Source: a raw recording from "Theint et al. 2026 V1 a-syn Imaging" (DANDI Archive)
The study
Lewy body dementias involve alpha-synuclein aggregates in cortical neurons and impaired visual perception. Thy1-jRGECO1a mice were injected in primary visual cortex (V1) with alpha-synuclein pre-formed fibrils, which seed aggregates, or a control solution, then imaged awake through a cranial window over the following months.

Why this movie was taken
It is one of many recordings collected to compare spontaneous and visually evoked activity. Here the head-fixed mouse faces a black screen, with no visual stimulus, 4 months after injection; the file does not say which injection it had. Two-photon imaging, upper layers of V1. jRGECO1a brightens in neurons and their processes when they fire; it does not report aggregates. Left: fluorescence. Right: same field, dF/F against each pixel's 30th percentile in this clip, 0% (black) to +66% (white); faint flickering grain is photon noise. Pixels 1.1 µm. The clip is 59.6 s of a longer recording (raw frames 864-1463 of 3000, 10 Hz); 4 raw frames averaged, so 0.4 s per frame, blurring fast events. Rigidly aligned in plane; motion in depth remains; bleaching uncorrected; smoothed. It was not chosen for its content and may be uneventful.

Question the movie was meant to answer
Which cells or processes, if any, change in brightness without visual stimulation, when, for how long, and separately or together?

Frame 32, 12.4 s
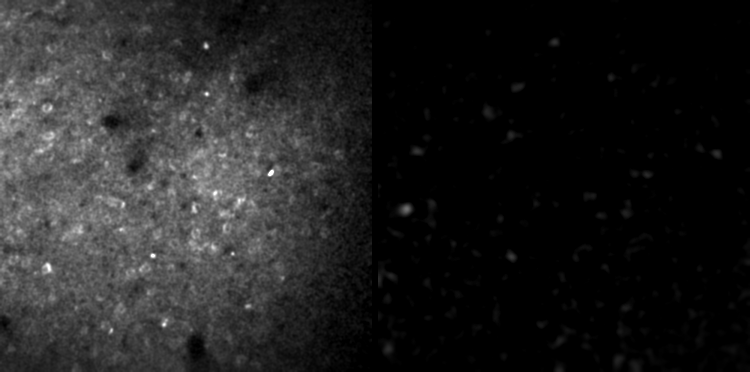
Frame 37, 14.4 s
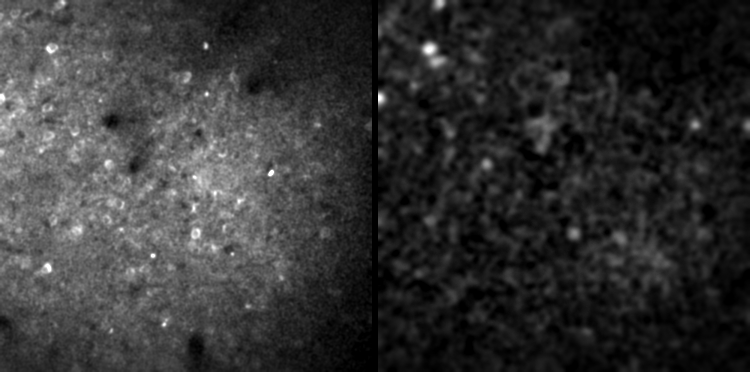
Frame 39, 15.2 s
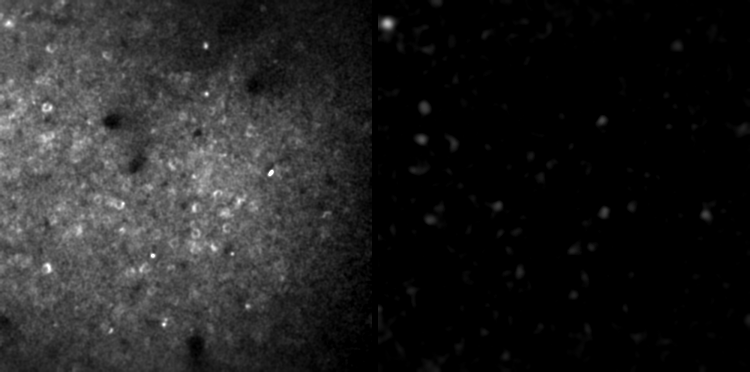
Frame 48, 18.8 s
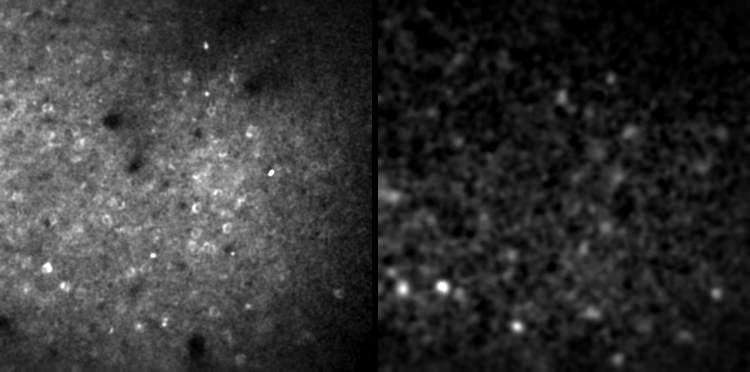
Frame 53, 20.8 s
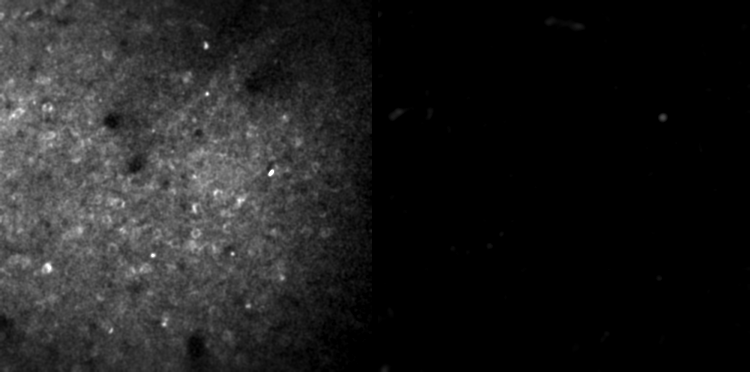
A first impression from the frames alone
Neuropil lulls often recur about 3 s apart; an aliased heartbeat could mimic this. The low moments already noted fall at 12.4, 15.2, about 17.8 and 20.8 s, then 26.0, about 32, 34.8 and 37.6 s. Many gaps are therefore 2.6-3.0 s or about twice that, although later gaps (41.6-43.2, 52.0, 55.6, 58.8 s) are less regular. The notes treat each lull as an isolated drop in shared input. A loose slow rhythm of cortical or arousal drive is one reading. A second reading was not considered. An awake mouse's heart beats at roughly 10 Hz, close to the 10 Hz raw frame rate, so pulsation could alias into a slow beat. In a raster scan, different rows would also sample different cardiac phases, which could make the upper and lower field appear to alternate (37.2, 52.4 and 54.4 s). The left-right contrasts at 25.2, 34.8 and 59.6 s do not fit that simple account. The timing comes from frames and notes; both mechanisms are inference.

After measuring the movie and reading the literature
Brain background dips are real, barely rhythmic
In a mouse facing a black screen, the background glow of nerve fibres dips across the whole imaged field (10 of 11 deep dips reach every part of it), but only 4 of 10 gaps are about 3 s long, other recordings do not show that spacing, and the row timing does not fit a heartbeat distorted by scanning.

First, what came out against or could not be tested. No body signals, full raw frames or source paper were available, so the cause of the dips is unknown. The 3 s spacing did not repeat: 4 of 10 gaps are 2.4-3.2 s here, but 5 of 45 in the five other movies.

What is seen is simple. The background between cell bodies, which carries calcium signals from many axons and dendrites, dims repeatedly; 10 of 11 deep minima reach all 16 tiles of the field, at nearly all of the reader's early times. In this movie, brightness or focus is an unlikely cause: 8 of 8 steady static spots follow the dips at less than half the strength of nearby neuropil, whereas an injected brightness change reaches 8 of 8. Among all 31 bright spots, many probably active cells, sparing is only partial. The exclusion is weaker in other movies (6 of 8, 6 of 8, 4 of 8, 3 of 5 spots; one untestable).

The rhythm is weak. Gap regularity does not exceed chance, and the 0.35 Hz bump has p=0.31 when every frequency is allowed for. It moves to 0.23 Hz in the second half. The method does find the 4 s stimulus cycle in grating movie 167 (p=0.005), but not in 749. Pooled spontaneous movies show a borderline excess (p=0.047 or 0.020), while the two other mice alone do not (p=0.27). A loose rhythm stays possible.

A heartbeat sampled row by row should sweep 240-370 degrees of phase down the picture and largely cancel in the mean. Measured spreads are 7-19 degrees in six of six movies, and the travelling component is as large in the wrong direction (0.15) as in the right one (0.14); injected aliases of a quarter or more of the signal stand out in this movie. This rejects the alias as main cause, not as a small addition, and assumes the scan fills most of the frame time.

Could the processing have made it? Clip-wise dF/F was not used; the fluorescence panel was. Averaging four frames could fold 2.15 or 2.85 Hz breathing to 0.35 Hz at 12-16% of its amplitude; unlikely, but untested. A one-minute excerpt limits any test of rhythm. Smoothing and alignment cannot create field-wide dimming (inference).

Shared neuropil fluctuation in mouse V1 is published (PMC5519560). Irregular shared drive is the best reading for these six clips from five mice; arousal is inference.

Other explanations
1. Weak loose rhythm near 0.33 Hz in spontaneous activity (about 15%). For: pooled maximum over four movies p=0.047 (Hann) or 0.020 (no taper); the other three p=0.113 or 0.033; band test in the other three p=0.027. Against: two other mice alone p=0.27, maximum at 0.65-0.68 Hz; their band test is p=0.020 or 0.153 by window; peak drifts between halves; 5 of 45 gaps in other movies; band chosen from this movie; two of four movies are one mouse.

2. Cardiac alias through the raster as the main cause (under 3%). For: 10.0 Hz listed rate. Against: 6 of 6 movies lack the sweep; the fitted component is equal in the alias and opposite directions, on either axis. Limit: a minor component below about a quarter of the common signal would be missed. If each frame were scanned in a small part of 100 ms, the sweep would shrink: the 17-18 degree trends in 174 and 749 would then need about 5 ms scans (inference). An optical pulse should also dim static spots; in this band they give -0.006±0.0025 against 0.020.

3. Breathing at about 2.15 or 2.85 Hz folded to 0.35 Hz by 4-frame averaging (under 5%). In phase across the field, so the row test is blind to it; averaging leaves 12-16% of its amplitude. The optical form is opposed by static spots; a respiration-locked neural form is untested.

4. Laser, detector or depth motion (under 5%). Static spots below half of neuropil gain: 8 of 8 here, 6 of 8 in 174, 6 of 8 in 096; not clean in gratings (4 of 8 in 167, 3 of 5 in 749), where 749 also failed its injected control (2 of 5 read low), and too few spots in 063. So this exclusion is firm only for the main movie.

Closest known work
Nearest opened paper: PMC5519560 (Front Neural Circuits 2017). Neuropil in layer 2/3 of mouse V1 is strongly co-modulated (noise correlations 0.6-0.85 out to nearly 200 µm), read as shared input. Same: coherent V1 neuropil fluctuation, including quiet wakefulness. Differs: OGB/GCaMP6s, grating trials; the passages read give no lull timing or 0.3 Hz rhythm. What is left as new: only a possible loose 0.33 Hz preference, which is not established here.

PMC10070758 (opened, passages): about 0.4 Hz LFP cycles of variable length in awake rat prefrontal cortex and hippocampus, locus coeruleus neurons phase-locked. Same: loose time scale. Differs: species, areas, method, maze task.

PMC5648115 (opened, passages): widefield GCaMP6 in anesthetized and awake mice in 0.08-0.4 and 0.4-4 Hz bands. Same: spontaneous cortical calcium at these frequencies. Differs: scale; no specific 0.3 Hz peak seen in the passages read.

PMC5105162 (abstract only): rapid waking cortical state tracks pupil and adrenergic/cholinergic activity; a possible cause, untested.

PMC6230988 (abstract only): respiration-related aliasing in rodent fMRI; similar sampling artefact, other method.

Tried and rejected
- Gap regularity in six movies: no excess over AR(1) surrogates here; 174 significant at some thresholds only; the two other spontaneous mice at none.
- First static-spot test included clipped spots and is not relied on; the second chose spots by total variability, which could favour unmodulated ones; the third chooses them by variability unrelated to the lulls and gives the same result in the main movie.
- Vessels as a non-neural reference: in the main movie relative gain 0.018-0.041 against 0.034-0.050 in the rings, contaminated by surrounding neuropil; not discriminating, and not support for the neural reading.
- Comparison of row and column slopes: rows vary a little more (SD 0.025 against 0.019), which alone would lean towards a row effect, but the travelling-component test finds no preferred direction.
- Positive control for a rhythm: seen in grating movie 167 at 0.25 Hz; not in grating movie 749, so the method may miss weak rhythms.

